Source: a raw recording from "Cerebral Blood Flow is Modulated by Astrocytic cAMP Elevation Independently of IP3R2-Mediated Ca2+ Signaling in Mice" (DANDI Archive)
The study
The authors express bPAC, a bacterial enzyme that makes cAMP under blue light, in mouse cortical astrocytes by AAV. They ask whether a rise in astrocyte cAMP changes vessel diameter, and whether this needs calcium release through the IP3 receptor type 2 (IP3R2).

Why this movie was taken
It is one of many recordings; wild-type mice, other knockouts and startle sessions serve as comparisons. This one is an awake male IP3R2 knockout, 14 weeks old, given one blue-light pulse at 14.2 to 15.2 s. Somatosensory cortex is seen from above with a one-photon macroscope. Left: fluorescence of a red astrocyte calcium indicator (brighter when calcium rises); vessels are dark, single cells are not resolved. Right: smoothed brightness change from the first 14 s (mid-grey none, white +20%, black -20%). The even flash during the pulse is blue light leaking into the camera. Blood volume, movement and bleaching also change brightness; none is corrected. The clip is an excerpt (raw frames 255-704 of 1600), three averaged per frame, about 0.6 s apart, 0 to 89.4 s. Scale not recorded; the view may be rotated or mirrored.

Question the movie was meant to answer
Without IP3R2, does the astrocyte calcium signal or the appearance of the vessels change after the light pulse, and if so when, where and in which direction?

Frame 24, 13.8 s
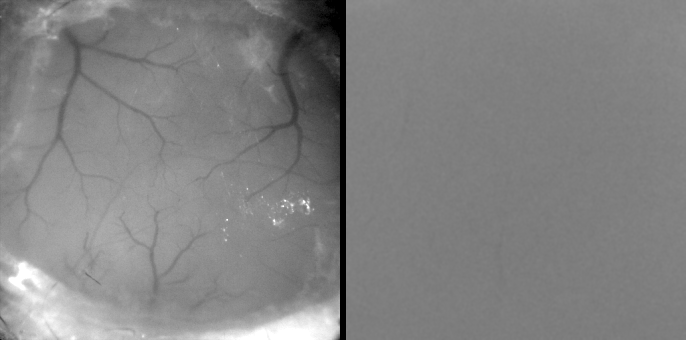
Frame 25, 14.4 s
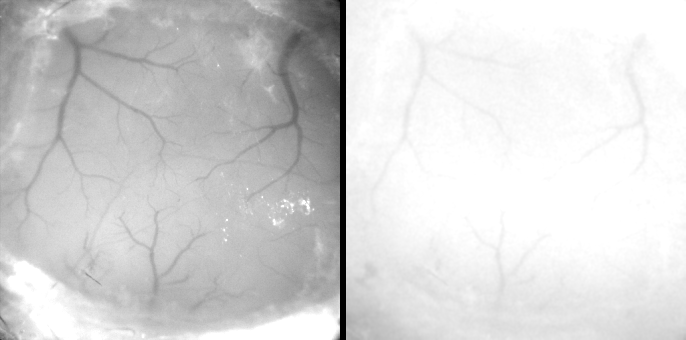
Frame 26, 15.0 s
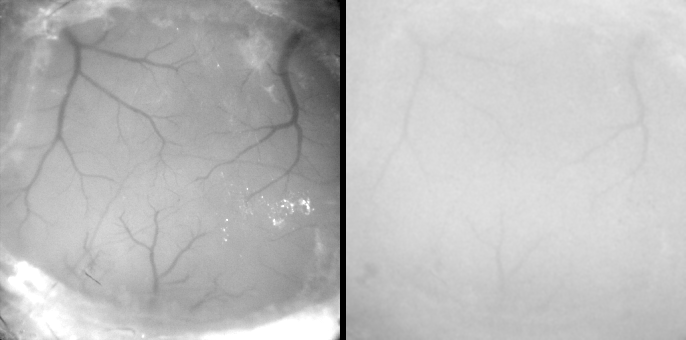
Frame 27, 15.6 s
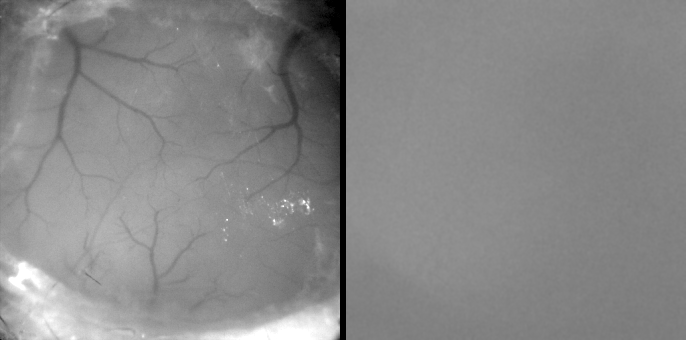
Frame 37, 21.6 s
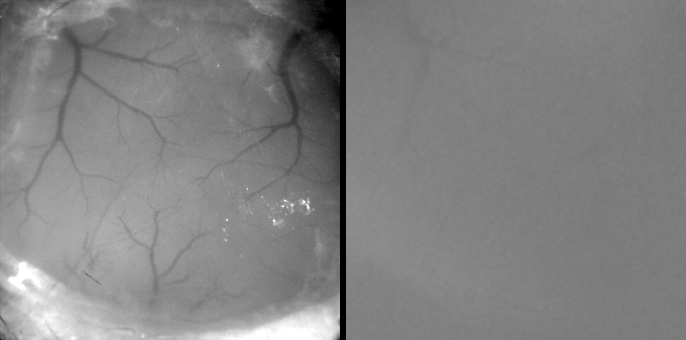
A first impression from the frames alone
Slow regional astrocyte brightening after the bPAC pulse although IP3R2 is absent. Seen: once the light is off, the sheet stays 1 to 2.5% above baseline. By the first trunk's lower branches it climbs further, to 4 to 5% at 16.8 to 20.4 s, then falls within about 1.2 s of 20.4 s. It is weakest beside the second trunk, has no wavefront, and does not follow the pattern of leaked light. Known: IP3R2 is the main astrocyte store-release channel, but calcium signals independent of it have been reported. Inference: part of the rise may be calcium entering or released by another route downstream of cAMP. Blood does not explain it easily, because the first trunk is slightly dark while nearby tissue is bright. Indicator photoactivation should be greatest at once and decay, whereas this grows and holds for some seconds. The notes report similar rises in a repeat and in two other knockouts, larger in one wild-type recording. The same side of the window is strongest in each, which could reflect expression or illumination.

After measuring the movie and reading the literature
Astrocyte signal brightens after light despite missing IP3R2
In two mice lacking the main calcium-release channel of astrocytes, a one-second blue-light pulse meant to raise astrocyte cAMP was followed in all four recordings by a one-sided brightening that was gone within about 10 s, but without a control lacking the light-driven enzyme it cannot be called calcium with confidence.

The control that would settle this, the same pulse in mice with the indicator but no bPAC, is not in the dataset. What follows establishes a signal, not its cause.

Astrocytes release calcium mainly through IP3R2, so this knockout mouse should respond little to a cAMP pulse. Yet after the light goes off, the lower left of the window is 2.5% above baseline, climbs to 4.4%, reaches 4.8% at 19.8 s and is back to baseline by about 23 s; the right side stays below 0.9%. The left-minus-right difference averages 3.7% over this period against at most 0.5% without stimulation, and the tissue did not move. It recurs in 4 of 4 knockout recordings, but from two mice, since the two 'other knockouts' are one animal. The one wild type, an older mouse, responds two to three times more and for longer. A startle session in the same mouse shows nothing comparable, although a response of this size would have been plain there.

Blood contributes. Vessels lighten across the window at 19-20 s and account for part of the second hump and the sharp fall; the repeat has a single peak, so the plateau is not a stable feature. Correcting for vessel contrast leaves most of the response. That test is limited: vessel contrast explains only a quarter to a third of the spontaneous brightness variance in knockouts, so a blood-volume change between visible vessels is not excluded.

Photoswitching of the indicator is the serious rival. Red indicators built on mApple brighten after blue light without calcium. In purified R-GECO1 this fades with a half-life under a second, whereas here the regional signal keeps growing after light-off in 4 of 4 knockout recordings. The growth beats chance fluctuation clearly in the second mouse but only narrowly in the first. The indicator is unnamed. Response maps in two different mice nearly coincide in camera coordinates (r 0.93-0.96), so light delivery or a standard injection site shapes them; the flash itself is a poor match.

I judge IP3R2-independent calcium the best single account, at about 40%, with photophysics at about 30%. Its link to cAMP is inferred. Small IP3R2-independent astrocyte calcium signals are already known; new would be their evocation by an astrocyte cyclase. Against a general route, olfactory-bulb astrocytes raise cAMP through beta receptors without calcium transients. The source paper could not be opened and may plot these very traces.

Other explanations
1. Blue-light photoswitching or other photophysics of the indicator (about 30% as main cause). For: known calcium-independent brightening of mApple-based indicators; map fixed to the apparatus; first post-pulse map correlates 0.89-0.98 with the later map, so one cause could serve for both. Against: R-GECO1 photoactivation decays with half-life 0.56-0.94 s, whereas this signal grows after light-off and lasts 5-6 s; response does not follow the flash map in knockouts (r with flash % -0.49 to -0.09; in the wild type +0.31). The flash is only a proxy for irradiance and is partly saturated in 103/104.
2. Haemodynamics (about 17%; a contributor of up to about 1% for certain). For: cAMP effects on vessels are the study's subject; vascular events modulate this trace. My vessel-contrast predictor is weak: the earlier R2 of 0.76-0.89 was mostly trend; with trend removed vessel contrast explains only 24-32% of lower-left variance in knockouts and 9% in the wild type. It therefore does not exclude a parenchymal blood-volume change. Against: vessels on the left are unchanged or slightly darker at 15.6-18.6 s in the main movie; correction leaves 4.5% at 16.8 s; vascular fluctuations are shared left/right (gain 1.0-1.3), while this response is 5 or more times larger on the left in the main movie, but only 2-3 times in 87 and 104. Light alone dilates vessels, which should darken the tissue.
3. Arousal by the visible flash (about 6%): no regional event in the startle session, whose stimulus times are not stored.
4. cAMP-linked pH or cell-volume effect on the indicator, or other tissue response to light (about 7%): not testable here.
Motion (at most 0.1 px) and residual leak are excluded.

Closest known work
Nearest: PMC12293227 (opened): small residual astrocyte calcium events persist in Itpr2-/- awake cortex by IP3R2-independent routes. Left as new, if the signal is calcium: evocation by a cAMP-making enzyme, and its regional size and time course over seconds. Differs: spontaneous/behavioural events, two-photon GCaMP, no cAMP.
PMC12554215 (opened): astrocyte photoactivated cyclase DdPAC raises blood flow; its synaptic potentiation persists in IP3R2-/-. The passages I read report no astrocyte calcium imaging after the light.
PMC3586699 (opened), PMC4846379 (opened), PMC13167472 (opened): blue-light photoswitching of mApple-based red indicators, the main artefact risk.
PMC5290324 (opened): blue light alone dilates vessels without astrocyte calcium rise (-4 +/- 1%).
PMC8019746 (opened): light-evoked Gq astrocyte calcium with a retinal-free light control; different pathway.
PMC10487464 (opened): Opto-Gq study by overlapping authors; only references matched my terms.
PMC13355343 (opened): in olfactory-bulb astrocytes beta receptors raise cAMP, and calcium transients came via alpha1 and alpha2 but not beta receptors; this counts against a general cAMP-to-calcium route.
PMC4429056: tried, not in the open collection.

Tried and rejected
Motion: rejected. Residual blue leak: rejected as main cause. Display processing: both panels agree. The three-frame average and 0.6 s step cannot create a response lasting 5-6 s, but they hide events under 0.6 s, and raw-frame timing was not available; spatial smoothing of the right panel blurs the rim edge; no temporal smoothing is visible, since the frame before the flash stays at baseline. The excerpt starts at raw frame 255; earlier frames were not seen.
My own first vascular regression was flawed: its lag terms included flash frames and its R2 included trend. Repeated without lags; the response remains but the vascular test is weaker than it first looked. Spontaneous-fluctuation PC1 correlates with the response map (0.61-0.90 in knockouts), which speaks somewhat for shared tissue or illumination factors. A second bump at about 21.6 s in 103 coincides with vessel lightening, so left-minus-right does not fully cancel blood. Travelling wave: rejected. 103 and 104 as two mice: rejected.

